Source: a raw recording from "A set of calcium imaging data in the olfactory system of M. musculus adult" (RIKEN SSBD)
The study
In vivo two-photon GCaMP imaging at several stages of the adult mouse olfactory system, comparing activity during nasal airflow (natural breathing, artificial sniffing or continuous flow) and during odors at several dilutions.

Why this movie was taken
It is one trial of a series pairing guaiacol or acetophenone with periodic or continuous airflow. Here the odor is guaiacol 1:1000 with periodic airflow, one artificial sniff per 0.6 s (both inferred from file labels, the sniff period also from the series' signals). The tissue is olfactory bulb, mitral/tufted cells, inferred to be their dendrites in glomeruli; GCaMP variant not recorded. Both panels show the same 509 x 24 µm strip, 0.66 µm per pixel. Top: fluorescence, gray. Bottom: dF/F against the mean of 47-52 s, blurred: black no change, red +30%, yellow +80%, white +150% or more, blue -25%, cyan -50%. 207 frames, 0.106 s apart, each the mean of 3 scans, cover 47.0-68.8 s of a 76 s recording. Odor onset, about 54 s, is inferred from other trials; offset and sniff times are unknown. There is no motion or bleaching correction, so drift can mimic signal. The trial was not chosen for what it shows.

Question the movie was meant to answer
Does fluorescence in this strip change with the artificial sniffs or around the inferred odor time, and if so where, when and in which direction?

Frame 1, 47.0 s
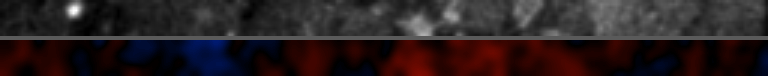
Mitral and tufted cells, the output neurons of the olfactory bulb, are probably being imaged here through their dendritic tufts in glomeruli, where they receive glutamate from the axons of olfactory sensory neurons. Each glomerulus gathers axons expressing one receptor type, so guaiacol should excite only some of them, while periglomerular and short-axon cells can inhibit others. Known work also shows that airflow alone can drive sensory neurons, partly mechanically, so artificial sniffs every 0.6 s could pace calcium in these dendrites before any odor arrives. GCaMP reports that calcium, but its slow decay will blur successive sniffs together.

The tissue is now in its pre-odor state, about 7 s before the inferred onset. Resting fluorescence is uneven: one compact bright body, perhaps a soma or a process cut in cross-section, lies in dim neuropil. Diffuse, finely textured neuropil, plausibly glomerular, fills the other half, interrupted by brighter patches; one is star-shaped with a thin process running to its neighbour, so these may be cell bodies and thick dendrites beside glomeruli. Against the baseline mean, the bright patches and their neighbours sit modestly high, up to roughly 15%, and a patch of the dim neuropil sits slightly low, by about 10%. This could be one phase of sniff-locked activity, but a single frame cannot separate that from spontaneous activity, noise or drift.

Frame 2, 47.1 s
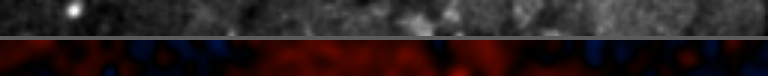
The tissue remains in its pre-odor state, and no response can yet be assigned to a sniff. Over this 0.1 s, the neuropil on the dim side of the bright patches moves from near baseline to modestly above it, still within about 30%. The low patch farther into the dim neuropil shrinks and breaks up, while part of the bright patches and the neuropil beyond them slip back toward baseline. The compact bright body stays where it was, which argues against a large shift of the tissue.

If mitral and tufted dendrites were entering a sniff-driven rise, glutamate from sensory axons could raise calcium within this time. However, fluorescence goes up in one stretch and down in its neighbour, and a fall this quick is faster than most GCaMP variants decay. Noise or slight drift across the patchy neuropil is therefore at least as likely. A sniff-locked origin would require the same stretch to rise again about every 0.6 s, or six frames.

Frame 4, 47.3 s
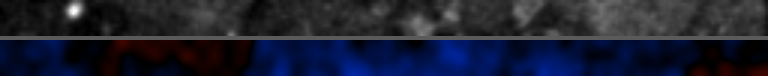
The mitral and tufted dendrites in the central stretch of neuropil lose GCaMP fluorescence together, as expected if their calcium is falling after a sniff-driven peak. The stretch containing the bright patches goes from modestly above baseline, through near zero, to nearly 10% below it within 0.2 s, and the low signal extends into the brighter neuropil beyond. The dim neuropil nearer the compact body stays slightly high, and the transition lies near a dark gap in the tissue that may be a glomerular border.

A decline this broad and coherent makes independent pixel noise, which I weighed heavily earlier, less likely. If it is neural, sensory glutamate input is probably pausing while calcium is cleared, perhaps with help from periglomerular inhibition. The bright patches dim while keeping their place and outline, so sideways movement is an unlikely cause. However, the fall is fast for GCaMP, and movement in depth could still contribute. A matching rise near 47.7 s would favour sniff pacing, though rhythmic movement could mimic it.

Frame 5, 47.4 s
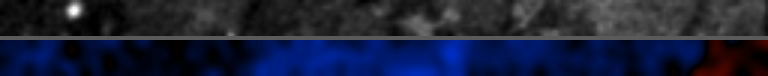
Calcium in the mitral and tufted dendrites is probably still falling across most of the strip, consistent with a pause between sniff-driven inputs. The dim neuropil nearer the compact body, slightly high 0.1 s ago, has now dropped to around or just below baseline, and the stretch between the dark gap and the bright patches has sunk further, to roughly 10-15% below, as have the patches themselves. In the neuropil just beyond the patches the low signal holds, so the decline there may be nearing its floor. A step in depth persists at the dark gap, which keeps a glomerular border there plausible.

The far end of the brighter neuropil does the opposite, with its faint rise, about 5%, becoming more continuous. Neighbouring glomeruli can follow a sniff at different phases, so this could be separate input arriving. However, a broad fall with a rise at one end also fits slight tilting or depth movement of the tissue, even though the compact body holds its place.

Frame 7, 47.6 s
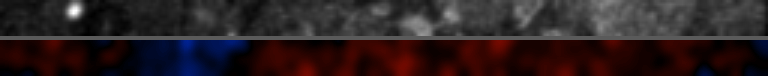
Mitral and tufted dendrites across most of the strip now regain GCaMP fluorescence, probably as the next artificial sniff renews glutamate release from sensory axons. From the dark gap through the bright patches and into the neuropil beyond, the signal climbs from about 10-15% below baseline to modestly above it in 0.2 s, so 47.4 s was the trough. The high state returns about 0.5-0.6 s after that at 47.0-47.1 s, close to the predicted sniff interval, although one cycle does not establish a rhythm.

The dim neuropil between the compact body and the gap instead sinks slightly low, having also stayed high when its neighbours first fell. The far end, which rose early, is already back near baseline. These offsets suggest glomeruli following the sniff at different phases, with the gap a plausible border. The bright patches brighten in place with the same outline, which argues against sideways movement, but rhythmic depth movement could still produce part of the sequence.

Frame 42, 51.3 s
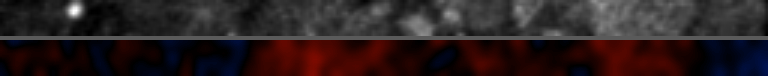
Before the odor arrives, the mitral and tufted dendrites are still cycling, and their baseline has not visibly changed. From the dark gap to the far edge of the brighter neuropil, the signal falls from modestly high at 50.7 s to about 10-15% below baseline at 51.0 s, then is modestly high again by 51.2-51.3 s. That trough comes 3.6 s after the one at 47.4 s, with a similar cycle at each of the six artificial sniffs between, so sniff pacing is now much better supported than it was from one cycle.

The rhythm has three timings, not two: the dim neuropil before the gap peaks about 0.2 s after the central neuropil, and the far end peaks about 0.2 s before it. These offsets change at visible tissue borders, favouring separate glomeruli receiving input at different phases, perhaps shaped by inhibition. A single back-and-forth movement would tend to give only matching or opposite swings, and the bright patches stay in place throughout. The fall is about as fast as the rise, unusual for GCaMP, so some airflow-locked depth movement remains possible.

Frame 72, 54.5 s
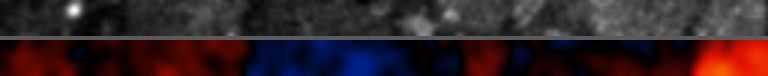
Odor-driven excitation has probably begun in the mitral and tufted dendrites at the far end of the strip. After a modest rise at 54.0 s, their GCaMP fluorescence slipped back to just below baseline by 54.3-54.4 s, then jumped within one frame to roughly 20-45% above it. The second rise comes 0.5 s after the first, so it roughly keeps the sniff phase but is larger. Guaiacol carried in by a sniff probably recruits sensory axons of a sensitive receptor type, adding glutamate to this glomerulus.

The signal stops sharply at a dark border, as expected for a single glomerulus. The rest of the strip keeps cycling: the central neuropil bottoms at 54.0 s, five sniffs after 51.0 s, and is low again now, while the dim neuropil before the gap is high. Movement may still shape those swings, but explains this larger local jump less well. Recurrence on following sniffs would confirm an odor response.

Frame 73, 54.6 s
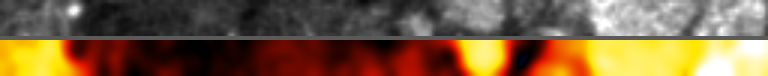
Guaiacol now appears to excite mitral and tufted dendrites in several glomeruli on the same sniff. Within 0.1 s, GCaMP fluorescence at the far end climbs from about 30% to around 135% above baseline. The brighter neuropil beside it jumps from near zero to roughly 100%. A rounded patch about 30 µm across beyond the bright patches, and the neuropil outside the compact body, reach roughly 85-90%. The sharp border I read as one sensitive glomerulus at 54.5 s now looks more like a difference in latency, with the far end leading by a frame.

Such a steep, shared rise suggests that sensory axons release glutamate nearly synchronously, probably driving bursts in the output neurons. Selectivity remains: the central neuropil only climbs from just under 10% below baseline to about 10% above, close to its usual sniff swing, and the dim neuropil before the gap slips toward baseline. Movement, which could explain the earlier swings of about 20% from trough to peak, hardly accounts for a doubling while the compact body stays in place.

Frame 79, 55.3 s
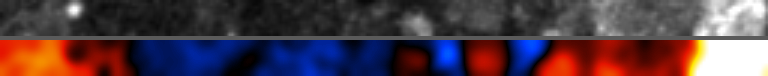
The odor response now separates the glomeruli by how long their mitral and tufted dendrites hold calcium. Fluorescence peaks at 54.7 s, with the brighter neuropil near 140% above baseline, then falls: the rounded patch is near baseline by 55.1-55.2 s and the brighter neuropil only modestly high. The far end stays at roughly 100% or more, then climbs again at 55.3 s as the rounded patch and the neuropil outside the compact body also turn upward. That is about 0.6 s after the first shared jump, so the next sniff probably adds excitation, strongest where sensory input is strongest or longest-lasting.

The central neuropil did join in, one frame late and to about 30-40%, so my 54.6 s note understated its response. It then drops 10-15% below baseline, while the dim neuropil, which never rose, slides to nearly 10% below; the borders of the rounded patch fall further, to 20% or more. This shared low could reflect odor-recruited inhibition or a pause in sensory input, though movement remains possible. The rapid decay also weakens my objection that the earlier falls were too fast for GCaMP.

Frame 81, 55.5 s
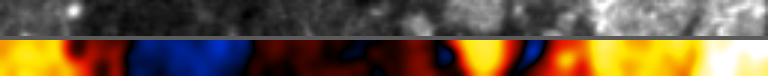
Guaiacol excites the responsive mitral and tufted dendrites a second time, confirming that the response recurs. By 55.4 s GCaMP fluorescence jumps from roughly 20% to 70% above baseline in the brighter neuropil, from 15% to about 75% in the rounded patch, and from 45% to about 80% outside the compact body, then nearly levels off by 55.5 s. The far end again led by a frame and now eases slightly in places, so its input probably arrives earliest and lasts longest.

The brighter neuropil peaks lower so far than near 140% on the first rise, perhaps through receptor adaptation or presynaptic inhibition of sensory axons. The repeat comes nearer 0.7 s than the 0.6 s I gave, so response latency may vary between sniffs.

The central neuropil recovers from about 10% below baseline to just above it, while the dim neuropil before the gap stays about 10% low. The dim neuropil has now been below baseline for a full sniff cycle, so guaiacol seems to suppress it while its neighbours are excited. That supports a border at the gap and confines my idea of sustained inhibition to that side of it.

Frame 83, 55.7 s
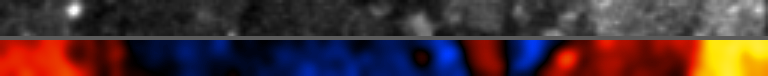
The mitral and tufted dendrites are clearing calcium from their second guaiacol response, at rates that differ between glomeruli. In 0.2 s GCaMP fluorescence in the brighter neuropil and the rounded patch drops from about 75-80% above baseline to roughly 10-20%, while outside the compact body it falls only to about 30%. The far end holds above 100% for one frame, then declines to around 80%. If all these cells carry the same indicator, GCaMP can decay at least as fast as in the quickest regions, so the slower ones probably still receive sensory input or clear calcium more slowly.

The neuropil flanking the rounded patch sinks to about 15-25% below baseline, and the central neuropil slips nearly 10% below it. Periglomerular and short-axon cells could be inhibiting these neighbours between sniffs, but the central swing is no larger than before odor, so airflow-locked movement remains possible. The dim neuropil before the gap instead eases back toward baseline without reaching it, still out of step with its neighbour.

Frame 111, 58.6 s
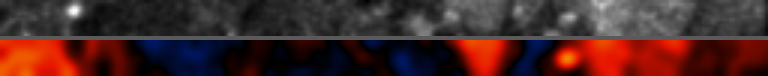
Guaiacol still drives the responsive mitral and tufted dendrites about 4 s after their first response, with one excitation per sniff. The far end still leads by a frame, jumping from about 10% above baseline at 58.1 s to roughly 85-90% at 58.2-58.3 s. Instead of holding near 100%, though, its GCaMP fluorescence falls back to about 10% by 58.6 s, and its peaks have shrunk sniff by sniff from about 145% at 55.9 s. This corrects my 55.7 s suggestion of slow calcium clearance there: earlier prolonged input fits better, probably since shortened by receptor adaptation or presynaptic inhibition.

The weakening is local to that glomerulus. The brighter neuropil again reaches about 75%, as on each sniff since the second, while the rounded patch peaks near 90%, higher than on the second response. In other recordings glutamate input also adapts in some glomeruli and not in others over repeated inhalations [PMC8059884]. A small bright profile beside the rounded patch pulses between about 25% and 60%, never returning to baseline, perhaps a responsive cell.

The dim neuropil stays about 7% below baseline with a smaller swing than before odor, so it shows a weak sustained suppression. The central neuropil's sniff swing has also shrunk, to about a third of its earlier size, although airflow continues. Airflow-locked movement should not stop with odor, so this loss favours a neural origin for much of those swings.

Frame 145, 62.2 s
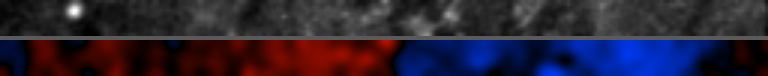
Guaiacol's broad excitation has ended, probably because the odor has been withdrawn, although its offset is unrecorded. The dendrites outside the compact body, in the rounded patch and in the brighter neuropil follow three more sniffs after 58.6 s, the last peaking near 80% at 60.2 s, then collapse together to baseline by 60.6-60.7 s. The strongest responders now pass below it: throughout the latest sniff cycle the brighter neuropil stays about 10-20% below the pre-odor mean and the rounded patch up to 15% below, while outside the compact body it is near baseline. Lingering periglomerular inhibition, presynaptic suppression of sensory axons or afterhyperpolarization of the output neurons could hold calcium low.

Only the far end still pulses strongly. Its peak drops from about 70% at 60.1 s to 25% at 60.7 s, then reaches about 40% at 61.8 s and returns near baseline by 62.1 s. Each sniff may still carry enough residual odor for a sensitive receptor, or airflow itself may be driving this glomerulus more strongly for a while.

The central neuropil, which had held near zero, jumps to about 25% above baseline between 60.6 and 60.9 s and now stays roughly 10-20% high, while the dim neuropil loses its suppression and resumes full swings. A step this abrupt, timed to the end of the odor response, fits rebound or release from inhibition much better than slow depth drift.

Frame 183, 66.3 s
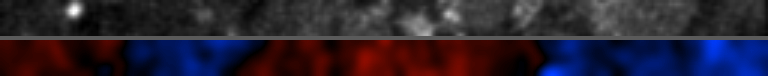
The far end, the last region still following guaiacol, has stopped its large pulses. They recurred every 0.6 s while fading, about 33% at 62.5 s and 25% at 63.6 s, and were almost gone by 65 s. Throughout the latest sniff cycle its mitral and tufted dendrites stay below the pre-odor mean, about 5-20% down, cycling only weakly. Residual odor has probably cleared below what its receptor detects, and this glomerulus may now enter the suppression its neighbours showed earlier.

Those neighbours are recovering slowly. The brighter neuropil remains low, by about 5-13% instead of 10-20%, and the rounded patch again swings from below baseline to slightly above. The bright patches dip at 65.9-66.0 s and recover by 66.2 s, while the dim neuropil before the gap is high at 65.8-66.0 s and then low, so the offset timing seen before odor has returned there. The central neuropil has eased from about 16% to 8% above baseline, with a much smaller sniff swing than before odor. This slow decay after an abrupt step at 60.6-60.9 s fits fading rebound or release from inhibition; drift may add to it but would not explain the step.

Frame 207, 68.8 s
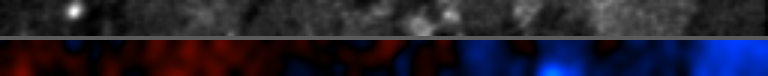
Most mitral and tufted dendrites have returned to sniff-paced cycling, with two exceptions: the far end, the last glomerulus to follow guaiacol, now looks suppressed, and the central neuropil has not regained its rhythm. At the far end GCaMP fluorescence stays about 15-20% below baseline through the whole cycle without a large pulse, somewhat lower than at 66.3 s. Lingering inhibition or afterhyperpolarization could cause this, as I guessed for its neighbours, whose brighter neuropil has recovered to about 10% low or nearer baseline.

The bright patches and rounded patch bottom at 68.4 s, four sniffs after the dip at 65.9-66.0 s, and recover by 68.6 s. The dim neuropil before the gap keeps its own timing, high at 68.3 s, low at 68.5-68.7 s and rising at 68.8 s, with a swing at least as large as before odor.

The central neuropil has lost most of its raised level, so that offset was temporary, as fading rebound or release from inhibition would predict. Its sniff swing, however, is only about a fifth of its pre-odor size while its neighbours swing fully, so its input or excitability still seems altered. A small structure at the strip's edge beside the rounded patch has faded and reads about 25% low at every phase; it may have left focus or lost calcium, so local movement remains possible there.

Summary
Olfactory sensory axons release glutamate onto mitral and tufted dendrites in glomeruli, and GCaMP reports the resulting calcium. Before odor, most of the strip cycles weakly every 0.6 s, by about 10% either side of baseline where strongest (troughs at 47.4, 51.0, 54.0 s). From 54.5 s the far end brightens, and by 54.6-54.7 s the brighter neuropil, the rounded patch and the neuropil outside the compact body reach about 90-140%, probably as guaiacol recruits sensitive sensory axons. These dendrites then follow ten sniffs until about 60.6 s. After the first response they hold steady peaks, whereas the far end declines from about 150% to 70%, so adaptation is local to that glomerulus. The dim neuropil is instead held about 7% low throughout the odor. When the responses stop, the central neuropil steps up to about 25% and slowly decays, the brighter neuropil and rounded patch fall below baseline, and the far end keeps pulsing at up to about 40% before fading by about 65 s and ending 15-20% low.

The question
Fluorescence changes with the sniffs and, far more, with the odor. Sniffs alone: most regions cycle at 0.6 s before odor, with the dim neuropil peaking about 0.2 s after the central neuropil and the far end about 0.2 s before it. In a companion trial with continuous airflow this rhythm is absent before odor, so it depends on pulsed air. Sensory input is the likelier cause, since the bright patches do not shift sideways and the rhythm nearly disappears from the central neuropil during odor while airflow continues. Depth movement is not excluded, and sniff times are unrecorded. Odor: strong rises occur in the far end, brighter neuropil, rounded patch and outside the compact body (54.5-60.6 s), with one brief rise in the central neuropil (54.7 s) and a small sustained decrease in the dim neuropil. After odor: decreases in the brighter neuropil, rounded patch and finally the far end, and an increase in the central neuropil. The same late shifts recur in a repeat trial and in the continuous-airflow trial, so slow drift is an unlikely main cause.

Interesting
First, the far end leads each pulse by about 0.1 s, initially holds calcium longest, adapts most and outlasts its neighbours. Its receptor may be especially sensitive to guaiacol; in other work glomeruli differ in adaptation, which often grows with concentration [PMC8059884]. The pulses that outlast the odor recur in the repeat trial but are missing under continuous airflow, so each needs a puff of air, bringing either residual odor or mechanical drive. I am confident of the timing, less of the cause. A dilution series, odor-free air pulses and imaging of sensory terminals would test it.

Second, three timings share one sniff rhythm, changing at tissue borders. Airflow responses of sensory axons are known to differ between glomeruli [PMC13116878], so separate phases of input are plausible, with inhibition perhaps adding to them. Confidence is moderate. A calcium-independent co-label, recorded sniff times and a changed sniff rate would test it.

Third, the central neuropil answers odor with one brief rise, loses most of its sniff rhythm, then steps up within 0.3 s of the odor response ending, while the dim neuropil is released from suppression. Rebound or release from inhibition could explain this, but so could reduced sensory glutamate during odor: in other recordings suppressed mitral and tufted responses usually came with suppressed glutamate [PMC8059884]. Confidence is high for the change and low for the mechanism. Glutamate imaging, then local GABA-receptor block, would separate these.

